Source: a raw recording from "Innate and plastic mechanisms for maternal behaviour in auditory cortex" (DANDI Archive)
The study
Pups away from the nest emit ultrasonic distress calls, and virgin female mice can come to retrieve them while co-housed with a mother and litter. The authors imaged excitatory or inhibitory neurons in female auditory cortex during tones, recorded pup calls and calls morphed faster or slower.

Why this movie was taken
It is one of many recordings made to compare sound responses before and after pup experience, and was not chosen for what it shows. Mouse NV57 (C57BL/6), a virgin female, was co-housed with a mother and litter while slowed calls were played, and imaged after she had begun to retrieve pups. Prototypical calls (with the most common interval between syllables) were played; the label lists j5a, j6b and j4c. Sound times are not stored, so no change can be tied to a call. In vivo two-photon imaging of a calcium indicator (type not recorded) in excitatory neurons; a cell brightens as calcium rises with firing. One grey panel, 3.9 frames/s, 59.14 s cut from a longer recording (raw frames 861-1094 of 1220). Running mean of 3 frames (0.8 s), light smoothing, fixed contrast, gamma 0.7; no motion or bleaching correction. Scale not recorded; view may be rotated or mirrored.

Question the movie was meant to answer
Which excitatory neurons, if any, change in calcium during a period of prototypical call playback in this co-housed female, and when?

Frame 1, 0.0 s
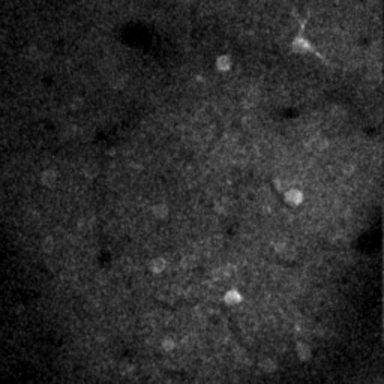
Excitatory neurons of this female's auditory cortex lie in a mesh of dendrites and axons (neuropil), crossed by blood vessels that probably make the dark gaps where no indicator is present. When such a neuron spikes, voltage-gated channels admit calcium, which binds the indicator within a fraction of a second and is then pumped out over roughly a second or more, so a burst should appear as a quick brightening and slower fade. In auditory cortex generally, firing to any one sound is sparse and varies between repeats, so most cells may stay quiet. The experiment asks whether calls with typical syllable timing recruit particular cells in a virgin that has begun retrieving pups.

At the start, a few neurons stand out: three compact, rounded somata, and one cell whose soma and emerging processes are both filled with indicator. Many others are barely above the neuropil, some as faint rings, as expected when indicator is kept out of the nucleus. The evenly filled bright somata could be firing, but heavy expression, indicator in the nucleus or raised resting calcium would look the same. One frame gives only a baseline; activity must be judged from change, and without sound times no change can be called a call response.

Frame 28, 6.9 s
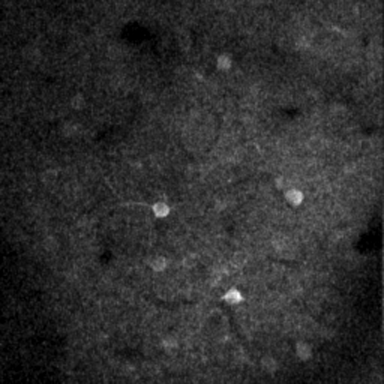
Separate neurons are going through calcium rises and decays at different times, as expected of sparse firing. The neuron whose processes were filled at the start loses most of its signal by about 4 s, with one small rebound near 2.3 s, and is barely above the neuropil now. This decay favours a recent burst over heavy expression as the reason it stood out. The uppermost rounded cell nearly doubles to a peak at about 3 s, then fades by 5.6 s, so it has probably fired modestly too.

From about 6.5 to 6.9 s, a soma left of centre that had been faint brightens sharply, along with a thin, curved neurite. Spikes have probably opened calcium channels in the soma and, by travelling into the neurite, there too; whether it is a dendrite or an axon is unclear. The lower bright neuron, which had been dimming, starts to rebound slightly earlier, from about 5.9 s, and rises above its starting level, so the two cells may share input.

The cell right of centre stays nearly steady, more like high baseline signal. A slight blur and shift near 5.6 s, probably brain movement, may exaggerate the dip there but cannot explain the newly bright cell.

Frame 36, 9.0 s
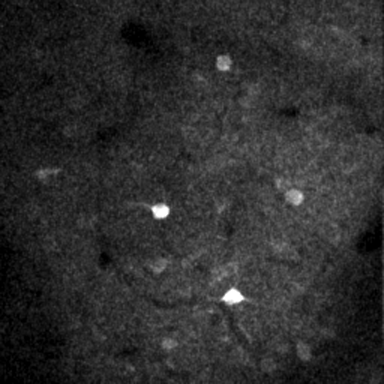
The left-of-centre neuron is building a large calcium rise, probably from repeated spiking that adds calcium faster than pumps remove it. Its soma goes from a ring at 6.9 s to solidly bright by about 8 s, where clipping hides its nucleus and true peak. Several thin processes light up around it, so at least some are probably dendrites, carrying calcium let in by back-propagating spikes. By 9.0 s they have mostly faded while the soma stays bright. Faster decay in dendrites than in the soma is also reported for cortical pyramidal cells (PMC6974354), though a small focus shift could remove thin processes from view too.

The lower neuron pauses only briefly near 7.3 s, then keeps climbing toward its ceiling at about 9 s, filling the bases of its side processes. Its rise overlaps its neighbour's but peaks later. At the far left, a faint cell and its process brighten from about 7.5 s, perhaps a weaker third response. The uppermost neuron then doubles between 8.5 and 9.0 s, a smaller rise that overlaps the others. Several cells may therefore share input in this interval, while most others change little.

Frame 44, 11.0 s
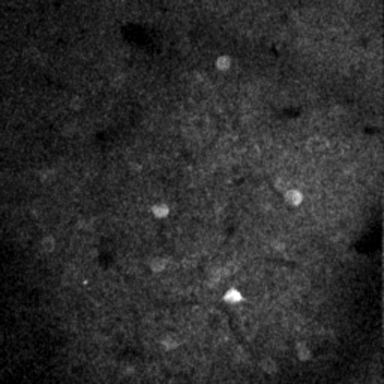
The strongly active neurons are now recovering, probably because firing has slowed and pumps are removing calcium faster than it enters. The left-of-centre soma falls steadily from clipped at 9.0 s to moderate grey by 11.0 s, and its last visible neurite disappears on the way. Its decay, with a time constant of about 1.6 s, fits calcium clearance plus slow release from the indicator. The lower neuron fades less and not smoothly: it dips by 10.0 s, rises slightly near 10.5 s and eases again, so it is probably still firing at a lower rate. The uppermost neuron, whose own small rise peaks at about 9.2 s, also fades.

The weak response at the far left fades as well. Below it, a ring-shaped cell brightens from 9.7 s, peaks near 10.0 s and then dims, a possible small, brief calcium rise in cytoplasm around an indicator-poor nucleus. A small focus shift could contribute to these fainter changes but hardly explains the left-of-centre soma's large, smooth decay, since the steady cell barely changes.

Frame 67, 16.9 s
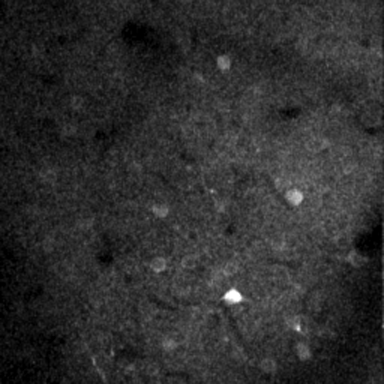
The two strongly active neurons now part ways. The left-of-centre cell finishes recovering: most of its remaining drop comes by about 12 to 13 s, then a slow tail leaves a faint soma with a ring-like rim, so pumps have probably brought its calcium close to rest with no new burst. The lower neuron keeps being reloaded. It loses most of its clipping by 11.5 to 11.8 s, jumps back by 12.3 s, and then wavers between partial dips and fresh rises up to 16.9 s. These repeated rebounds are better evidence of continued firing than a steady high signal would be.

A compact spot with a faint halo, to the right of and below the lower neuron, brightens within half a second at 11.3 to 11.8 s, weakens by about 13.6 s and strengthens again from 14 s. It may be local calcium entry in a process, or a small structure moving in and out of focus.

At 16.9 s, thin neurites light up at the lower left and near the centre with no bright soma attached, perhaps activity in cells lying outside this plane. A small focus shift could contribute, since some faint ring-shaped cells also look sharper.

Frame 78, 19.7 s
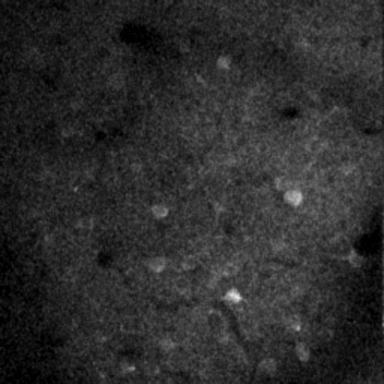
The lower neuron is finally recovering: its soma shrinks from a clipped patch at 16.9 s to a moderate signal by 19.7 s, and its side processes dim. Firing has probably slowed enough for pumps to outpace calcium entry. This descent over a few seconds supports the earlier view that continued spiking held it up, although clipping hides when the decay began.

Beside the large dark gap at the right, a faint soma and a thin process running inward brighten by 17.4 s. The process fades from about 18.4 s, while the soma dims more gradually. A brief burst invading a dendrite would fit, but so would tissue movement bringing the cell into focus.

Movement deserves weight because the lower-left neurites vanish as this process appears, return around 18.4 to 18.7 s, then are lost again. That weakens the earlier suggestion that they were active. The compact spot near the lower neuron also dims by the end, while the left-of-centre neuron shows no new burst.

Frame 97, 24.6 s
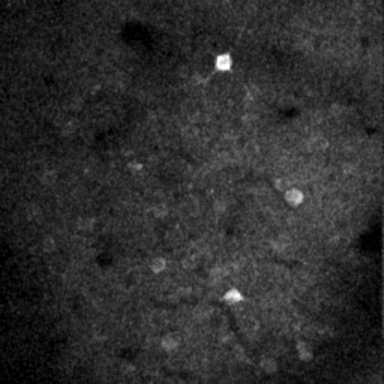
The uppermost rounded neuron has just fired a strong burst. Its soma stays dim through 23.8 s, then nears clipping by 24.6 s, with a slightly darker centre where the nucleus probably holds less indicator. Calcium channels opening during a rapid spike train would raise the signal this fast. A process now joins the soma to a short segment that was already faintly visible nearby, so that segment is probably its neurite, perhaps a dendrite invaded by spikes. The steady cell right of centre barely changes, which argues against a focus shift.

The lower neuron keeps recovering until about 21 to 22 s, then brightens again by 23.0 to 23.8 s, so it has probably resumed firing. Its rise begins before the upper cell's, again showing staggered rather than synchronous activity.

The upper of two ring-like somata left of centre sinks toward the neuropil by about 22 s, and the soma beside the right-hand gap disappears; calcium clearance or focus could explain either.

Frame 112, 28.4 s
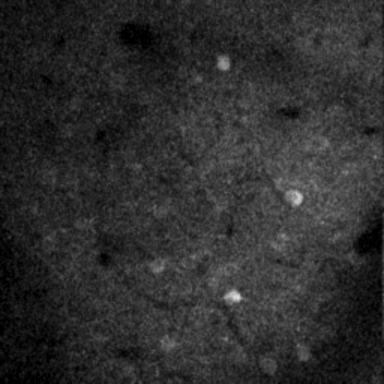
The uppermost neuron is recovering from its burst, probably because spiking has stopped and pumps and buffers are clearing its calcium. Its soma is still clipped at 25.1 s, drops quickly to moderate grey by 26.6 s, then declines more slowly. The connecting process is lost by about 26.6 s, ahead of the soma, as thin neurites generally clear faster, leaving the faint segment seen before the burst. The corners of the soma, probably process bases, fade too, and the cell looks round and evenly filled. That fill weakens the earlier idea of an indicator-poor nucleus: nuclear calcium may simply have lagged behind the cytoplasm.

The lower neuron has come down from its 23.5 s rise by about 25 s, climbs again to a second, smaller peak near 26.6 s, then loses about a third of its signal by 28.4 s. It has probably fired again and then slowed.

At the upper right, a short neurite without a visible soma brightens at 26.6 to 27.1 s and is gone by 28.4 s. It may carry a brief calcium rise from an out-of-plane cell, but a focus shift could also explain it.

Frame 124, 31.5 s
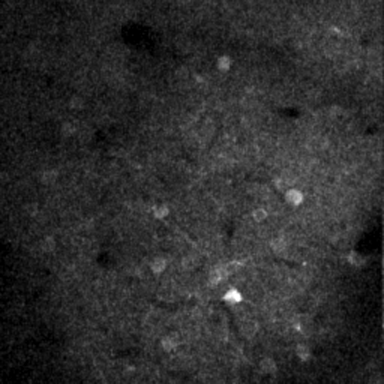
The lower neuron has probably paused and then fired again. Its soma dims until about 30.2 s, when pumps were outpacing calcium entry, then doubles to partial clipping by about 31 s. The uppermost neuron meanwhile continues its slow recovery.

Beside the right-hand gap, the soma and its inward process brighten together at 28.9 s. The process is nearly gone by 30.0 s, while the soma fades more slowly and begins to rise again by 31 s. This repeats the sequence seen near 17.4 s while neighbouring cells hold steady, so repeated bursts invading a dendrite now look likelier than tissue movement.

From about 30.8 s, the upper ring-like soma left of centre brightens modestly, probably a few spikes. At 31.5 s a thin-ringed cell near the steady neuron, a soft patch and neurites above the lower neuron, the compact spot and the upper-right neurite also stand out, and a faint neurite runs between that patch and the ring-like soma, so its owner is unclear. The steady cell and other faint somata do not change and the tissue barely shifts, so several cells being recruited together is likelier than a change of focus.

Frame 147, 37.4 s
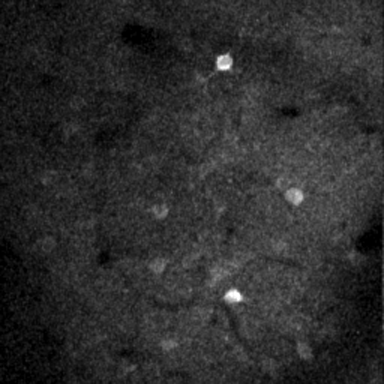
The uppermost neuron has fired a second strong burst about 13 s after its first. Its soma stays dim through 36.6 s, then by 37.4 s has a near-clipped rim around a darker centre, and the same process lights up again. The dark centre returning at onset is consistent with nuclear calcium lagging behind the cytoplasm, and the repeat supports that process belonging to this cell.

The lower neuron dims until about 33.5 s, climbs from 34 s and is clipped with its side processes filled by about 35 s, then eases, probably a fresh burst on top of ongoing firing.

The group that appeared at 31.5 s peaks together at about 32.0 to 32.2 s, except for the upper-right neurite, which is already fading. The thin-ringed cell clears within about a second and the compact spot, now showing short processes, soon after. The patch above the lower neuron proves to be a slightly out-of-focus soma with two long dendrites. Its dendrites fade by about 33.5 s, while its soma declines over several seconds. One dendrite runs past the ring-like soma left of centre and belongs to this cell. Quick rises followed by slower, cell-specific decays, with steady cells unchanged, fit brief firing better than a focus shift.

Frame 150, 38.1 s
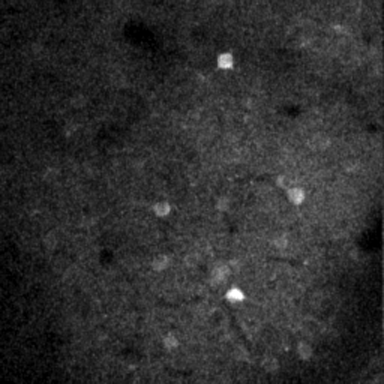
The uppermost neuron is already coming off its second burst, probably because the spike train was short and pumps and buffers are now lowering its calcium. Its near-clipped rim dims between 37.4 and 38.1 s while the connecting process fades almost to nothing. Its centre peaks slightly later than the rim and falls more slowly, so the soma now looks almost evenly filled, as after the first burst. This fits nuclear calcium catching up with the cytoplasm as the cytoplasm clears.

The lower neuron goes the other way: its clipped area widens and the bases of its side processes sharpen, perhaps from renewed firing. The upper ring-like soma left of centre also brightens modestly, with a clearer rim.

Tissue movement could account for part of both gains. The whole field shifts slightly from about 37.9 s, the vessel shadow below the lower neuron narrows, another appears beside the steady neuron, and several faint somata emerge together.

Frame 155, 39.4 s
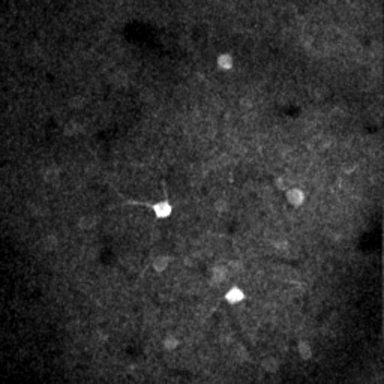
The upper ring-like neuron left of centre, the same cell that burst near 8 to 9 s, has just fired strongly, admitting calcium faster than pumps can remove it. Its soma is moderate until about 38.6 s and is nearly clipped by 39.2 to 39.4 s. A darker centre at 38.9 s largely fills in, which nuclear lag or clipping of the rim could produce. One process brightens alongside the soma at 38.7 s and a second by 39.2 s, so spikes are probably invading its dendrites. The earlier modest gain may have been the foot of this burst.

The lower neuron rises to heavier clipping over the same half second, so these two may share input. The uppermost neuron instead keeps clearing calcium, fading to moderate grey and losing its bright corners.

The lower neuron's outline changes from a dome to a diamond as nearby vessel shadows soften and other neurites appear. The field is slightly displaced here, so focus probably shapes these details, but it does not explain the left-of-centre burst, since the steady cell barely changes.

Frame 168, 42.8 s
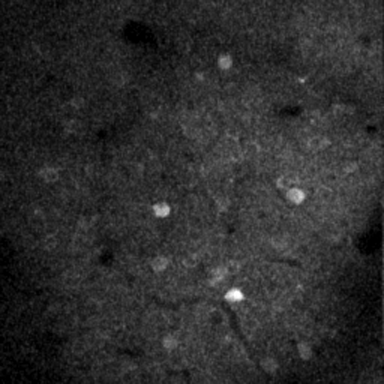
The left-of-centre neuron is recovering from its burst, probably because its spike train has ended and pumps are lowering its calcium. One dendrite is lost by 39.9 s and the other has nearly vanished by 40.5 s, while the soma falls from clipped at 39.9 s to moderate grey by 42.8 s. The descent halts from about 40.7 to 41.2 s, so a few further spikes may have slowed clearance, unlike this cell's smooth recovery after 9 s. Dendrites again clear before the soma. The uppermost neuron continues its slow tail without a strong new burst.

The lower neuron peaks near 40.4 s and stays heavily loaded until about 41 s, then its clipped area shrinks, so firing has probably eased. Its lower edge dims as the vessel shadow beneath it sharpens and the field moves back toward its earlier position, so its return to a dome shape is partly movement.

Short neurites near the right-hand gap light up at 39.9 to 40.5 s, when movement is greatest, and are gone by 41.0 s; an upper-right one appears at 42.8 s. Brief activity or focus could explain both.

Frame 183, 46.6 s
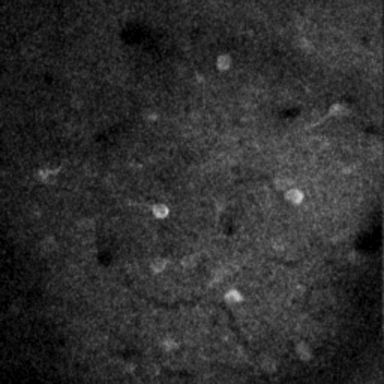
A previously quiet neuron, just right of the lower ring-like soma left of centre, has fired a brief burst. Its faint ring becomes a bright rim with a stub of process by 43.5 s, then fades to nearly background by about 45.3 s. The small load probably reflects few spikes, letting pumps clear it quickly. Its dark centre persists early in the decay, so indicator may be kept out of this nucleus.

The left-of-centre neuron clears calcium unevenly: a small rebound at 43.7 to 44.3 s interrupts the fall, which ends by 46.1 s. It then fires again by 46.6 s: its rim brightens around a darker centre and a leftward process lights up. The far-left cell and its process brighten with it. At the upper right, the lower of two faint somata, rising from about 45 s, gains a clear inward process, and the upper one, which was bright at the start of the movie, just begins to rise. These near-coincident rises could share input, though focus may exaggerate the faint ones; the steady cell barely changes.

The lower neuron has lost its clipping since about 43 s, so its firing has probably eased further.

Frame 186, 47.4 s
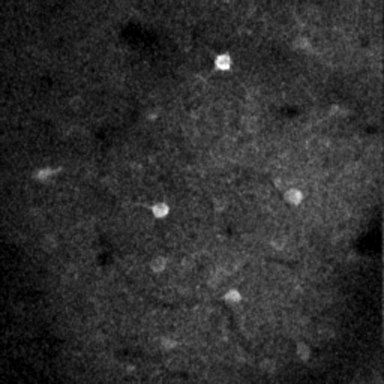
The uppermost neuron has fired a third strong burst, about 10 s after its second. Its soma is still moderate at 46.9 s, brightens by 47.1 s and is partly clipped around a slightly darker centre by 47.4 s. Its corners, probably process bases, light up again, and the neurite below it becomes faintly visible. This onset matches the previous two, as expected if a short spike train loads the cytoplasm before the nucleus.

The left-of-centre neuron, which rose about half a second earlier, brightens further while its darker centre fills in. Its leftward process shortens after 46.6 s, so spikes may be reaching its dendrites less for the moment. The two bursts overlap more closely than before, so shared input is possible, but one near-coincidence is weak evidence.

At the upper right, the lower soma and its inward process fade, mostly between 47.1 and 47.4 s, while the upper soma, after a small rise, pauses. Calcium clearance fits the first, although so fast a loss may include a small focus shift. The far-left cell remains bright, and the lower neuron stays at a low, nearly flat level.

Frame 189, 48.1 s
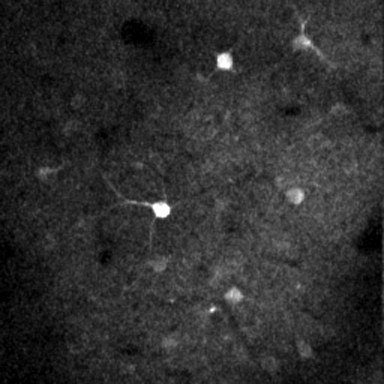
The left-of-centre neuron has fired further spikes on top of its last burst, driving calcium deep into its dendrites. Its soma clips by about 47.9 s, while the leftward process strengthens and forks, and thinner processes appear above and below the soma by 48.1 s. Several branches lighting up from one soma fit spikes back-propagating through much of the arbor, and this is its most extensive filling so far.

The uppermost neuron reaches its peak near 47.6 s and clips throughout as its darker centre fills; with the rim clipped, this alone does not prove nuclear lag. Its connecting process becomes clearer, so dendritic calcium probably remains high.

The upper of the two upper-right neurons, the one filled at the start of the movie, bursts from 47.6 s: its soma roughly doubles and its branched upward process and inward dendrite both light up again. The lower upper-right cell and the far-left cell dip meanwhile. A small spot flares just left of and below the lower neuron, in a different place from the earlier compact spot. The field shifts slightly and the lower neuron regains its diamond outline, so movement may contribute to the faint changes, but not readily to these strong, localised rises while the steady cell barely changes.

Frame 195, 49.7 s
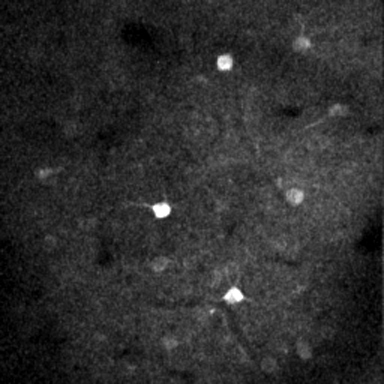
The lower neuron has just fired a fresh burst after several seconds of low activity, with calcium channels admitting calcium faster than its pumps can clear it. Its soma is moderate and nearly flat through 49.4 s, then by 49.7 s is clipped around a slightly darker lower middle, while its side-process bases and two thin upward processes light up, as expected if spikes invade its dendrites. The steady cell barely changes, so focus cannot explain this jump. The uppermost neuron, having fallen by about a third to 49.1 s, rises again at the same moment, with its rim leading, so the two may share a brief input.

The left-of-centre neuron is past its peak dendritic filling: its downward process is lost by about 48.9 s and its leftward fork by 49.2 s, leaving a stub. Its soma stays clipped, which could mean continued spiking or a partly hidden decay.

At the upper right, the neuron that burst at 48 s peaks near 48.4 s and then fades, dendrites first. The cell below it and its inward process recover from their dip by 48.9 to 49.4 s, probably a modest burst, and the far-left cell has a second hump near 48.6 s. The small spot beside the lower neuron fades over about a second.

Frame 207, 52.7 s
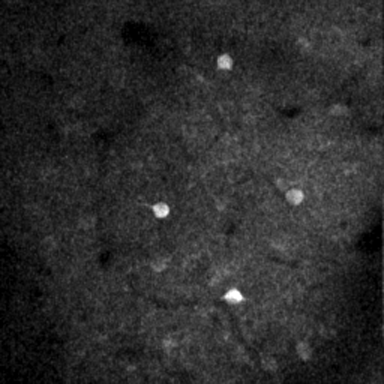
Several neurons now slow their firing, and their pumps clear calcium at overlapping times. The uppermost neuron's second rise peaks at about 50.0 s, then fades smoothly to moderate grey, so it fired again rather than merely holding its earlier peak. The left-of-centre soma stays clipped until about 50.2 s and falls by nearly half by 51.5 s. It then stops falling and edges up as its leftward stub becomes clearer again, so a little firing has probably resumed and its recovery is incomplete. The far-left cell sinks toward the neuropil by about 51.7 s, as does the upper of the two upper-right somata, leaving a slow tail. The cell below it loses its inward process by about 51 s, ahead of its soma, which has a small rise near 51.8 s.

The lower neuron's burst peaks near 50.1 s, with side and upward processes filled, at the same time as the uppermost cell's. Its upward processes then vanish while the soma stays largely clipped, so spiking may continue at a lower rate.

Short neurites at the far upper right light up at 51.2 to 51.7 s and are nearly gone by 52.2 s, perhaps brief activity, in the same place as the neurite seen near 27 s.

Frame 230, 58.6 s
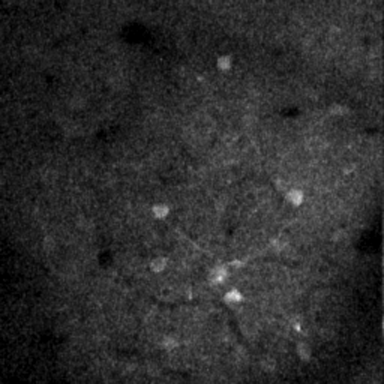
The left-of-centre neuron interrupts its recovery with renewed firing: its soma climbs from about 53 s and stays high, partly clipped, until 55.3 s with the leftward process visible. After a dip at about 56 s and a smaller rise at 56.5 s, its pumps regain control, and the soma reaches moderate grey by 58.6 s, having lost the process. The lower neuron rebounds from 56.0 to 56.5 s and the uppermost one, which had been fading, rises slightly by about 57 s. These three small rises fall within a second, perhaps a shared input, before all three decline.

The thin-ringed cell fires its second clear transient, appearing at 54.0 s, peaking at 54.5 s and clearing within about 2 s. The lower upper-right cell peaks with it, its largest rise of the movie, and loses its inward process ahead of its soma. A small structure below and left of the uppermost cell flashes at 53.5 s.

By 58.6 s the out-of-focus soma above the lower neuron lights up with its two long dendrites, as at 32 s, and the compact spot rises with it. Recurrence of the same branching pattern while the steady cell barely changes points to firing rather than movement, though some focus change cannot be excluded.

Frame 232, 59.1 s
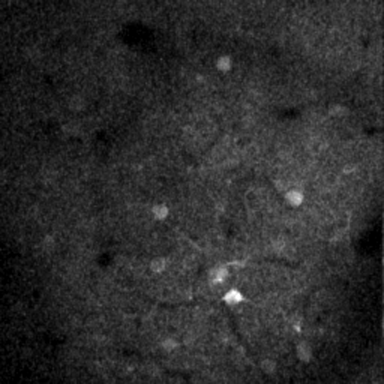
The lower neuron has probably fired again as the recording ends, with calcium entry outrunning its pumps. Its soma is unchanged at 58.9 s, then gains nearly half by 59.1 s, with only a small part clipped, and the bases of its side processes brighten a little as in earlier bursts. This rests on a single final frame, so its size is uncertain. Vessel shadows change little and other somata stay level or dim, which makes focus alone an unlikely cause of the jump.

The left-of-centre neuron keeps clearing calcium, ending dimmer and evenly filled, while the uppermost barely changes. The out-of-focus soma above the lower neuron stays bright, but its thin dendrites and the compact spot weaken, as in its earlier transient, when dendrites cleared first. Other neurites appear near the right-hand gap, from activity or a small movement.

Over the minute, these three neurons carried the strongest repeated activity. Their onsets were often staggered but sometimes nearly coincided, and several weaker cells also fired briefly. Without sound times, none can be called a call response.

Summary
Excitatory neurons in this female's auditory cortex admit calcium when they spike, then pump it out over seconds, so bursts appear as fast brightening and slower fading. Most neurons stayed quiet; three dominated, with onsets often staggered but active periods that partly overlapped. The lower neuron was active for much of the minute: it rose from 6 s, was reloaded repeatedly until about 17 s, recovered by 19.7 s, then rose again at about 23, 26.6, 31, 35, 39, 49.7 and 56.5 s, and in the last frame. The left-of-centre neuron burst at 7 to 9 s, rose slightly near 31 s, then fired strongly at 39 s, 46.6 to 50 s and 53 to 55 s. The uppermost neuron burst at about 24.6, 37.4, 47.6 and 50 s, with smaller rises near 3, 9 and 57 s. Dendrites often lit up with these bursts and usually faded before the soma. Of two upper-right cells, the upper was decaying at the start and burst again at 48 s; the lower rose from 45 s and peaked at 54.5 s. A thin-ringed cell fired at 32 and 54.5 s, and an out-of-focus cell above the lower neuron lit up with two long dendrites at 32 and 58.6 s. Tissue movement was clearest near 5.6, 38 to 42 and 48 s. A steady cell right of centre helped separate firing from focus shifts.

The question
Partly. The movie shows which excitatory neurons changed and when: the uppermost neuron (24.6, 37.4, 47.6 and 50 s), the left-of-centre neuron (8.4, 39.4, 48.6 and 54 s) and the lower neuron (for example 9, 12.3, 35, 40.4, 50.1 and 56.5 s). Smaller rises occurred in the far-left cell (9, 47 and 48.6 s), a small ring-shaped cell (43.7 s), the thin-ringed cell (32 and 54.5 s), the cell above the lower neuron (32 and 58.8 s), the cell by the right-hand gap (17.5 and 29 s) and the two upper-right cells (48.4; 47, 49.4 and 54.5 s). It cannot say whether calls drove any of them, because sound times are missing. Nor does it show that co-housing or retrieval changed them: a pup-naive recording of this mouse shows what appears to be the same field, and the lower neuron is already active for long periods there, but the calls differed and one minute of each is not a controlled comparison. Clipping also hides peak sizes.

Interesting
1. In the uppermost neuron's second burst, the least clipped, the centre peaks about 0.25 s after the rim and fades more slowly; other bursts look similar but are clipped. Nuclear calcium may lag behind the cytoplasm, perhaps linking firing to gene expression. However, in cultured hippocampal neurons the nuclear envelope added no measurable delay (PMC1950097), so indicator behaviour, clipping or averaging could be the cause. Low to moderate confidence. Test with nuclear-targeted and cytoplasmic indicators imaged faster.

2. The lower neuron shows prolonged, repeatedly renewed activity, while the other two fire more separated bursts. The lower cell is also the most persistently raised of the three in a pup-naive recording and in another made after retrieval began, so this looks like a lasting property of the cell or its input. Fairly sure the patterns differ, unsure why. Test with targeted recordings in silence and during calls, then identify the cells.

3. Neurons near the lower cell lit up together at 32 s, and the out-of-focus one showed the same soma and two long dendrites in another recording. Separately, the left-of-centre neuron's arbor lit most widely at 48.1 s, during overlapping activity in several cells. Shared input could recruit such groups and push calcium further into dendrites. Low to moderate confidence, since coincidences were few and the tissue shifted slightly near 48 s. Test with motion-corrected volumetric imaging, known sound times and many repeats.

